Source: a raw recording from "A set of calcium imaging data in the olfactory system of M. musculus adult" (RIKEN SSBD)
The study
In vivo two-photon GCaMP imaging of the adult mouse olfactory system (sensory neuron cell bodies, their axon terminals in glomeruli, mitral/tufted cells), comparing activity during nasal airflow and during odors at several dilutions.

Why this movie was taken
It is one recording of a series with odor under artificial sniffing, here fenchone 1:100 (dilution inferred from the file name), in a living tracheotomized mouse. GCaMP3 reports calcium, inferred to be in mitral/tufted cell dendrites in glomeruli. Both panels show the same 509 x 509 µm field, 1.99 µm per pixel. Left: fluorescence in gray, fixed contrast. Right: dF/F against the mean of 48-53 s, blurred: black no change, red to yellow to white increase, blue to cyan decrease. 88 frames, 0.429 s apart, 3-frame running mean, 39.9 to 77.3 s of an 81 s recording. Stimulus times are not recorded; onset near 55 s is inferred from signal timing in sampled trials of the series; offset is not given. Sniff cycles (0.6 s, inferred) are not resolved; flicker or banding may be aliasing. No motion or bleaching correction.

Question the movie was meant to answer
Does fluorescence change across the field around the inferred odor period, and if so where, when and in which direction?

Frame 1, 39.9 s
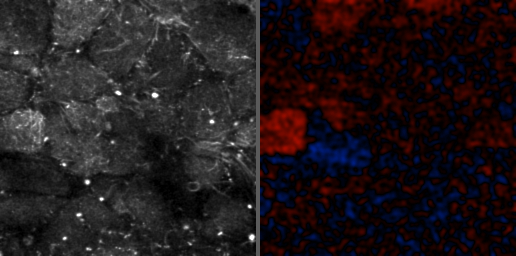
This field is the glomerular layer of the olfactory bulb, a mosaic of rounded neuropil territories roughly 60-130 µm across, separated by dim borders. In the mouse, sensory neurons expressing the same odorant receptor generally converge on the same few glomeruli and release glutamate onto mitral and tufted cell dendrites, while periglomerular and short-axon cells supply inhibition. GCaMP3, probably in those dendrites, reports calcium entering as they depolarize. Fenchone should therefore excite some glomeruli and may suppress others. Because the tracheotomy separates breathing from nasal airflow, artificial sniffing sets the rhythm, and airflow alone can drive sensory neurons; in awake mice, plugging a nostril lowers glomerular basal calcium (PMC13116878).

About 15 s before the inferred odor onset, the bulb is already active and uneven. One bright glomerulus, laced with dendrite-like fibers, holds about 13% more calcium signal than its own 48-53 s average, and the change fills its outline and stops at its border. Part of the large glomerulus beside it is below its average. Two other fenchone trials of this field open with the same pair of deviations, so they are probably tied to the protocol, perhaps to a change in airflow shortly before, rather than spontaneous; uniform bleaching cannot explain both signs. Weaker elevation over other glomeruli could include bleaching. Most of the remaining field shows only fine speckle, consistent with noise. The compact bright spots remain unidentified.

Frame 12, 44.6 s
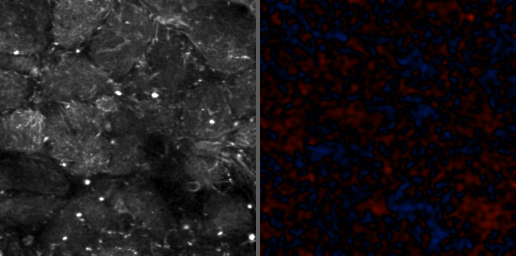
The glomeruli settle close to their resting calcium level, and no sustained response has begun. The fiber-laced glomerulus loses most of its excess within about a second, by 40.8 s. It then shows only faint, intermittent elevation, fading toward baseline by 44.6 s. The large glomerulus beside it rises from below baseline to about baseline or slightly above, then varies weakly around it.

A swing this short, which closes at the same moment in two other trials, probably marks the end of a response to a timed change in airflow rather than a spontaneous burst. GCaMP3 can decay on a sub-second to second timescale, so the drop could reflect calcium being cleared from the dendrites as excitatory drive falls. Glomeruli driven at different sniff phases could deviate in opposite directions, but sampling aliases the roughly 0.6 s cycle, so true timing and any lateral inhibition between the two cannot be read here. The remaining weak patches mostly shift between glomeruli, providing a fairly quiet background for judging fenchone.

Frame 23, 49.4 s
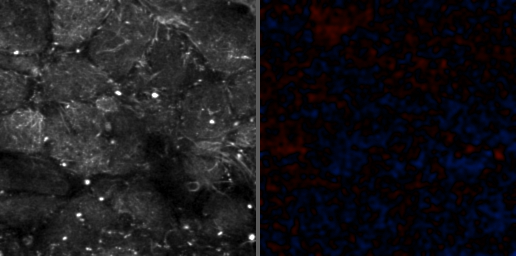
The mitral/tufted network stays in its pre-odor state: individual glomeruli wax and wane weakly and at different times, with no shared rise that would mark fenchone arriving. One glomerulus near the edge of the field, already faintly raised at 44.6 s, peaks at 45.1-45.5 s, about 8% above baseline, largely subsides by 46.3 s, rises again at 47.2-47.6 s and is near baseline by 48.5 s. A large glomerulus on the opposite side stays slightly elevated from about 46.3 to 48.5 s, so weak patches can last a couple of seconds. By 49.4 s that elevation has gone, while the fiber-laced glomerulus and a bright one at the field's edge are faintly raised.

Because these changes tend to fill single glomeruli, fluctuating receptor input or local inhibition probably contributes more than tissue movement does. The recurring rise could also be aliased sniffing. Quieting after 48 s is not firm evidence of calmer dendrites, since those frames help define the baseline.

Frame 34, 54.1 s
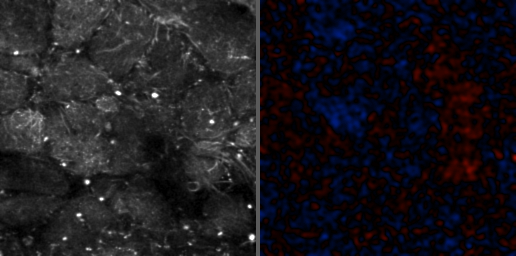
The glomeruli keep fluctuating weakly up to the inferred odor onset, some falling while others rise. The large glomerulus beside the fiber-laced one dips from 52.4 s to about 5% below baseline at 53.7 s, its deficit concentrating in one part, about 8% down, by 54.1 s. The bright glomerulus at the field's edge, faintly raised at 49.4 s, also falls by 53.2 s and stays a few percent low. Across the field, two adjoining glomeruli that were low at 50.2 s become faintly elevated and rise together by 54.1 s.

In the falling glomeruli, mitral/tufted dendrites are probably losing receptor drive or receiving more periglomerular inhibition, while the rising pair gains excitation. Early fenchone is unlikely to be the cause: neither of two other trials of this field shows a comparable dip, and the dip is only two to three times the usual pre-odor scatter. Part of that scatter repeats about every 1.5 s, the period a 0.6 s sniff should show when imaged every 0.43 s, so sniff-locked airflow drive contributes. Frames after 53 s also lie outside the baseline, so deviations show more readily.

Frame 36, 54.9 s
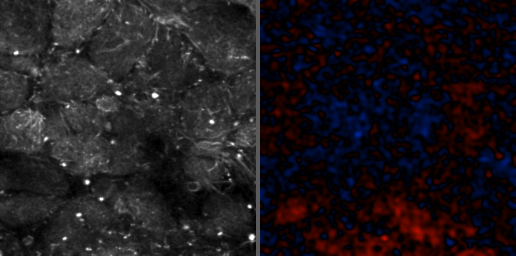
A group of glomeruli beyond the dark gap from the fiber-laced one now gains calcium together, the first change broad enough to suggest fenchone reaching the bulb. At 54.5 s this region shows little more than speckle; by 54.9 s one patch and a larger, irregular band rise above baseline. The band crosses dim borders rather than filling one outline, so several glomeruli or dendrites between them are probably involved. Receptor axons may be starting to release glutamate there, depolarizing mitral/tufted dendrites.

That region may not respond first: if each frame is scanned line by line, a sudden field-wide rise could appear only in the lines scanned last, and the running mean blurs its start. An airflow transient also remains possible.

The earlier rising pair fades, especially in one member, and the deficit in the large glomerulus becomes weaker and more diffuse. Both therefore look more like pre-odor fluctuation than the start of the odor response.

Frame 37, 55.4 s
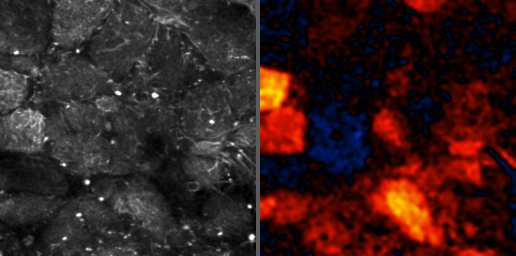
Mitral/tufted dendrites in a selected set of glomeruli now depolarize strongly, probably because fenchone has reached the receptors whose axons feed them. Within one frame, the edge glomerulus adjoining the fiber-laced one becomes among the strongest responders. The fiber-laced glomerulus also rises, sharply up to its border, and a smaller one across the large glomerulus joins them, as do a small fiber-rich territory near the far edge and one cut off by the field's far border. Such patchiness fits receptor-specific input better than a uniform airflow effect, though some glomeruli also respond to airflow.

Beyond the dark gap, the irregular band I read as several glomeruli resolves mainly into one elongated, strongly active glomerulus, with weaker gains around it. Its apparent head start may be a line-scan effect, so response order stays uncertain.

The large glomerulus between responders falls below baseline again, and the deficit now fills the territory. Its earlier dip had largely closed by 54.5 s, and two other trials show this fall without that dip, so suppression here probably comes with the odor; neighbor-driven periglomerular or short-axon inhibition, or lost receptor drive, could produce it. Paired opposite changes along fibers at the far edge suggest slight tissue movement there, not calcium.

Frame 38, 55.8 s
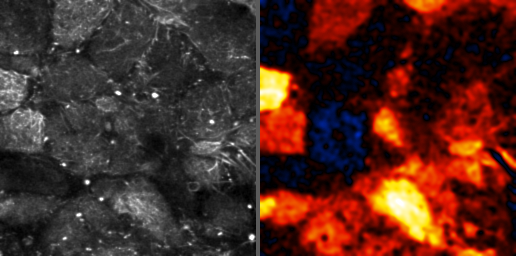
Fenchone-driven excitation is strengthening in the glomeruli already responding, and the active set is widening. Mitral/tufted dendrites in the elongated glomerulus and the bright one at the field's edge load still more calcium and are now the strongest responders. The smaller glomerulus climbs clearly, while the fiber-laced one at a similar scan level gains little. That difference probably reflects unequal receptor drive, local inhibition or sniff phase, rather than scan order alone. Another glomerulus, barely raised at 55.4 s, now rises throughout its outline. The three-frame mean could turn an abrupt onset into this ramp, so its slope is not the dendrites' own rise time.

Weaker gains now surround the elongated glomerulus; neighboring dendrites may be joining in, though out-of-focus fluorescence could contribute. The large glomerulus stays below baseline but does not deepen as its neighbors strengthen. This weakens simple inhibition scaling with neighboring activity, without ruling out saturated inhibition or lost receptor drive.

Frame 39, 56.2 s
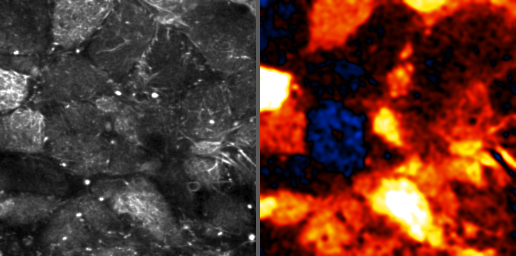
Fenchone-driven excitation keeps building in the mitral/tufted dendrites, but the responding glomeruli follow different courses. The edge glomerulus and the core of the elongated one now reach the top of the display range, so their further gains can no longer be ranked. The smaller glomerulus climbs to roughly 85% above baseline, the small fiber-rich responder near the far edge to about 70%, and the late riser near the bulb region's far border strengthens evenly up to its outline. The fiber-laced glomerulus has levelled off at about 30%. Its receptor input may be weaker or adapting, or presynaptic inhibition may be limiting glutamate release; calcium alone cannot separate these.

A beaded cluster beyond the smaller glomerulus also gains calcium, matching fine, punctate processes there. It may be a small glomerulus or dendrites running between glomeruli.

The large glomerulus stays suppressed, slightly more evenly, except for a small core near baseline. Stray light from rising neighbors would mask a deficit, so calcium there is probably truly low. The patchy dip in the glomerulus above it remains close to noise.

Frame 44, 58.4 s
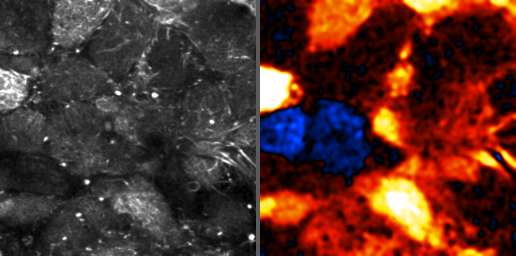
The fiber-laced glomerulus switches from excitation to suppression while fenchone-driven activity persists around it. Its mitral/tufted dendrites lose most of their excess calcium by 56.7 s, fall below baseline from the side facing the large glomerulus by 57.1 s, and are suppressed up to the border by 58.4 s, now more deeply than that neighbor. The levelling at 56.2 s was therefore probably a peak before reversal, which the running mean would blur. The small fiber-rich responder near the far edge also fades fast, from about 70% to 20% above baseline, without reversing.

Adaptation alone would explain lost excitation more easily than an undershoot. Delayed periglomerular or short-axon inhibition, or odor antagonism of airflow-driven receptors, could also remove the ongoing activity that kept this glomerulus bright. Focus drift is unlikely, because its neighbors keep their sharp responses, and two other trials show the same reversal.

The edge glomerulus stays at the display ceiling, and the late riser peaks at 56.7 s, then declines slightly. The elongated glomerulus's saturated core shrinks and weaker gains near it recede, consistent with partial adaptation or inhibition. The large glomerulus remains suppressed, losing its near-baseline core.

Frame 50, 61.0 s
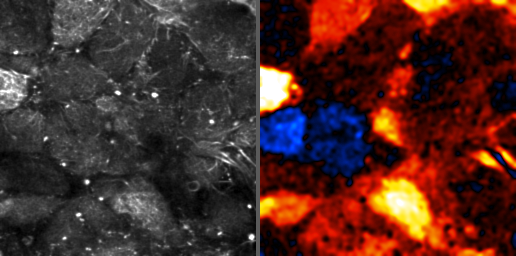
Fenchone-driven activity enters a slowly declining phase, but the suppressed glomeruli do not recover with it. The beaded cluster loses about half its excess calcium over some two seconds, the late riser and the smaller glomerulus about a third, while the elongated glomerulus loses less, its strongest core shrinking further. The edge glomerulus stays at the display ceiling over most of its area, which could hide a decline. Unequal fading argues against bleaching alone and fits receptor adaptation or feedback inhibition of receptor axon terminals, acting to different degrees. Odor offset is less likely, because strong excitation continues for seconds, longer than GCaMP3's usual decay.

The fiber-laced glomerulus remains below baseline, slightly deeper at about -19%, while the large one keeps its deficit and regains a near-baseline core. Suppression that outlasts the peak of neighboring excitation could reflect sustained periglomerular or short-axon inhibition, or continuing loss of airflow-driven input. Diffuse gains beyond the smaller glomerulus also recede, and a dim territory beside the beaded cluster dips patchily below baseline, too weakly to call inhibition.

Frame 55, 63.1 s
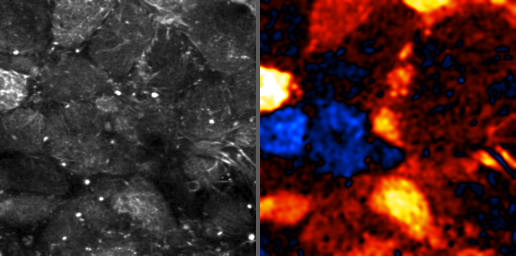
Suppression spreads slightly while the strongest fenchone-driven excitation keeps relaxing. A wedge of neuropil between the large, smaller and elongated glomeruli starts near baseline with only specks of deficit, then falls below it progressively from 61.8 s and is almost continuous with the large glomerulus by 63.1 s. It may be a tail of that glomerulus or a separate small territory losing ongoing drive. Its late, gradual fall would fit inhibition recruited through short-axon or periglomerular cells, but shrinking excitation or spilled light from its bright neighbors could also unmask an existing deficit.

The large glomerulus weakens briefly at 61.8 s, then its deficit returns more evenly; the fiber-laced one stays suppressed. The elongated glomerulus loses most of its near-ceiling core, consistent with continuing adaptation, whereas the beaded cluster has stopped declining. The glomerulus above the large one develops shallow, patchy dips as weak gains recede elsewhere, so bleaching or slow drift could contribute there. Persistent strong responses still give no clear sign of odor offset.

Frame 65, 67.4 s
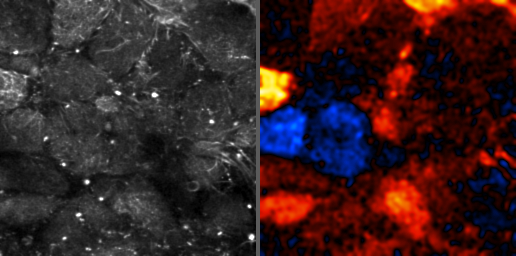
Fenchone-driven excitation drops abruptly after several seconds of slow decline, so receptor drive to mitral/tufted dendrites is probably ending. Until 66.6 s, the elongated and smaller glomeruli lose calcium only gradually, and the edge glomerulus falls back from the display ceiling. By 67.4 s, the elongated glomerulus has lost more than a third of the excess it held one frame before, while the smaller one and the responder level with the elongated one have each lost about a fifth to a quarter. The edge glomerulus and the late riser are only beginning to dim. Because the elongated glomerulus and its level neighbor are scanned late in each frame, a sudden withdrawal would show there first.

Two other trials of this field drop at the same time, about 12 s after the inferred onset, which fits the end of odor delivery, though offset is not recorded and a timed airflow change is possible. Tissue displacement stays well below a micrometer and does not jump, so movement is unlikely to explain the fall.

The fiber-laced and large glomeruli stay suppressed, so inhibition or lost airflow drive outlasts this fall so far. The wedge instead weakens and partly separates from the large glomerulus. It should have deepened if spilled light were masking its deficit, so that explanation now looks less likely.

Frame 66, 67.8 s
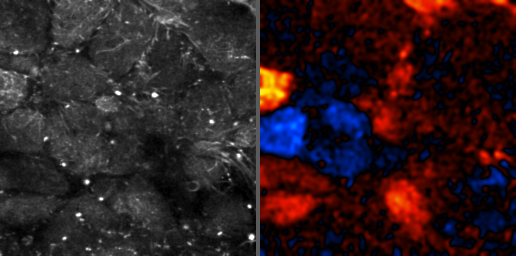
The glomerular map begins moving back toward baseline from both sides, which makes withdrawal of fenchone drive more plausible. Mitral/tufted dendrites lose calcium in every strong responder: the edge, smaller and elongated glomeruli, the territory cut off by the far border, and the responder level with the elongated one, now down by nearly half in two frames. The large glomerulus meanwhile starts to recover. A band through its middle returns close to baseline, while deficits persist above and below it.

Bleaching would deepen that deficit rather than lift it, so easing inhibition or returning receptor drive is more likely. One step of a running mean is thin evidence, but the large glomerulus recovers at this moment in two other trials as well. The patchy recovery may mean that different dendrites or subregions regain input at different times.

The fiber-laced glomerulus stays just as suppressed, so the two deficits probably do not share one fast inhibitory control. The dim neuropil of the dark gap beside it instead gains calcium faintly. This gain, shared by the other trials, appears as its bright neighbors fade, so it is not spilled light and may be a weak response to odor withdrawal.

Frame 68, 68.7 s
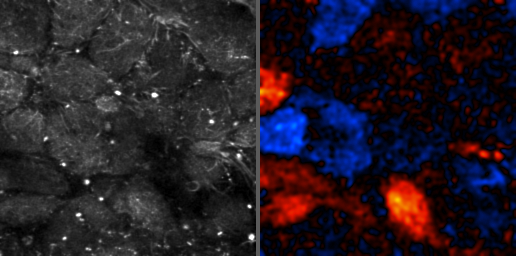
Fenchone-driven excitation collapses in some glomeruli, and two of them pass straight into suppression. By 68.3 s, mitral/tufted dendrites in the smaller glomerulus have lost nearly all their excess calcium. The late riser by the far border crosses baseline and by 68.7 s is suppressed up to its outline, about 12% down; the territory cut off by that border falls from strongly excited to a similar deficit. Both reversals recur in two other trials, so odor withdrawal probably triggers them, through post-odor inhibition or receptor drive falling below its airflow-driven level. The beaded cluster nears baseline and the edge glomerulus keeps declining.

The elongated glomerulus instead stops falling and regains a strong core by 68.7 s, and the small fiber-rich responder near the far edge begins to gain again. Withdrawal therefore drives some glomeruli down and others up, as expected if receptor drive and inhibition end at different rates.

The large glomerulus's middle slips slightly, but the glomerulus as a whole stays above its deficit before the fall. Shallow deficits extend through the wedge into territory the smaller glomerulus had occupied with excitation, while the fiber-laced glomerulus stays suppressed. The dark gap keeps its faint gain, and the glomerulus above the large one returns near baseline, arguing against uniform bleaching.

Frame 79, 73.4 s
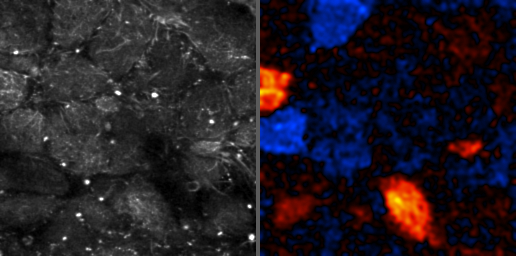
Activity now returns or persists in three glomeruli while weaker responses drain away. Mitral/tufted dendrites in the elongated glomerulus hold their regained calcium. The edge glomerulus stops declining, rises again by 69.6 s and stays about 45-55% above baseline through 73.4 s. The small fiber-rich responder near the far edge climbs to about 26% by 70-72 s, then eases. The responder level with the elongated one fades unevenly, and the weak gain beside it is nearly gone. All three rebounds follow the 67-68 s fall in two other trials, so they look like post-odor responses; lasting several seconds, they outlive GCaMP3 decay and need continuing drive, from lingering odor, persistent firing or release from inhibition. Some mouse juxtaglomerular neurons do respond at odor offset (PMC3578271).

Suppression also diverges. The territory cut off by the far border recovers most of its deficit, whereas the late riser beside it stays evenly suppressed. The large glomerulus keeps a shallow deficit, and the transient recoveries of its middle and lower parts near 69.6 and 70.9 s may be sniff-linked, since similar small swings recur roughly every 1.5 s, the alias expected of the sniff cycle. The fiber-laced glomerulus is only slightly less low. Such separate courses suggest local inhibition or receptor-specific loss of airflow drive; bleaching may add to the faint, spreading deficits elsewhere.

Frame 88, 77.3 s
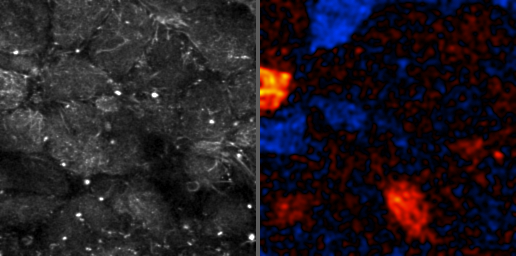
The two long-suppressed neighbors ease while post-odor excitation drains unevenly. The fiber-laced glomerulus loses about half its deficit by 76.9 s, then dips slightly again. The large one fades gradually toward baseline, and at 77.3 s its lower part, with the wedge beside it, reaches or slightly exceeds baseline while its upper part drops. Bleaching cannot lift a deficit, so inhibition is probably waning or airflow drive returning. The late riser beside the far border stays suppressed, so this recovery is not shared.

Mitral/tufted dendrites in the elongated glomerulus decline slowly, then fall more sharply at 77.3 s, and the small fiber-rich responder dims. The elongated glomerulus falls and the large one's lower part rises in the same frame in two other trials, without any jump in tissue position. These last steps are therefore more likely tied to the sniff cycle or a timed airflow change than to movement. The edge glomerulus stays strongly active, so its receptor input or post-odor firing has not ended.

Over 20 s after the inferred onset and about 10 s after the general fall in excitation, the field has not returned to its pre-odor state: glomeruli excited and suppressed on separate time courses still differ.

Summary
Olfactory bulb glomeruli receive receptor-specific input from sensory axons, while periglomerular and short-axon cells add inhibition. GCaMP3, inferred to be in mitral/tufted dendrites, follows the balance. Before odor (39.9-54.1 s), single glomeruli waxed and waned weakly, partly with the sniff cycle. At 54.9 s, activity began to rise beyond the dark gap. From 55.4 s, selected glomeruli depolarized strongly, chiefly the edge and elongated ones, probably driven by fenchone. The fiber-laced glomerulus rose to about 30%, then fell below baseline by 57.1 s, joining its large neighbor, which was suppressed as the response began. Most excitation declined from about 57 s and fell abruptly from 67.4 to 68.7 s, about 12 s after onset and at the same time in two other trials, so odor drive probably ended then. The late riser and the territory cut off by the far border switched to suppression, while the edge, elongated and small far-edge glomeruli rebounded. By 77.3 s, the fiber-laced and large glomeruli had partly recovered.

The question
Yes: fluorescence changes across the field in both directions, mostly in patches matching single glomeruli. Increases begin at 54.9 s, are strong by 55.4 s and widespread at 58.4 s. The large glomerulus is suppressed from 55.4 s, the fiber-laced one from 57.1 s and the late riser by the far border from 68.3 s. At 77.3 s, excitation and suppression both persist. The movie answers where and in which direction clearly; two other trials repeat the main pattern. When and why are answered only partly: odor times are unrecorded, so the end near 67 s is an inference, smoothing blurs onset, and sniffing is unresolved. Movement stays below a micrometer but affects the far-edge fibers, and bleaching may deepen faint deficits.

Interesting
1. Three territories switch from excitation to suppression: the fiber-laced one within about two seconds, the late riser and the far-border one about 13 s after onset, when odor drive probably ends. This could reflect differently timed inhibition or lost airflow drive. I am confident of the switches, which recur in all three trials, not of their cause. Imaging receptor axons and dendrites together, with and without GABA receptor blockers, would help separate these.

2. The edge, elongated and small far-edge glomeruli rebound after 68 s and outlast most other responders, suggesting lingering odor in sensitive receptors, sustained dendritic firing or release from inhibition. The rebound recurs in all three trials, so I am fairly sure of it, less so of its source. Recorded valve times, several odor durations, airflow-only trials and receptor-axon imaging would test this.

3. The large glomerulus falls with the odor, but its deficit does not scale with neighboring excitation. Elsewhere, stronger excitation went with stronger suppression in subsets of mitral/tufted glomeruli (PMC11908152, a preprint). Saturated inhibition or lost airflow drive could explain the difference; the dip before onset is absent from the other trials and probably unrelated. My confidence in a cause is low. Several dilutions, stopping airflow, and silencing short-axon cells would distinguish them.

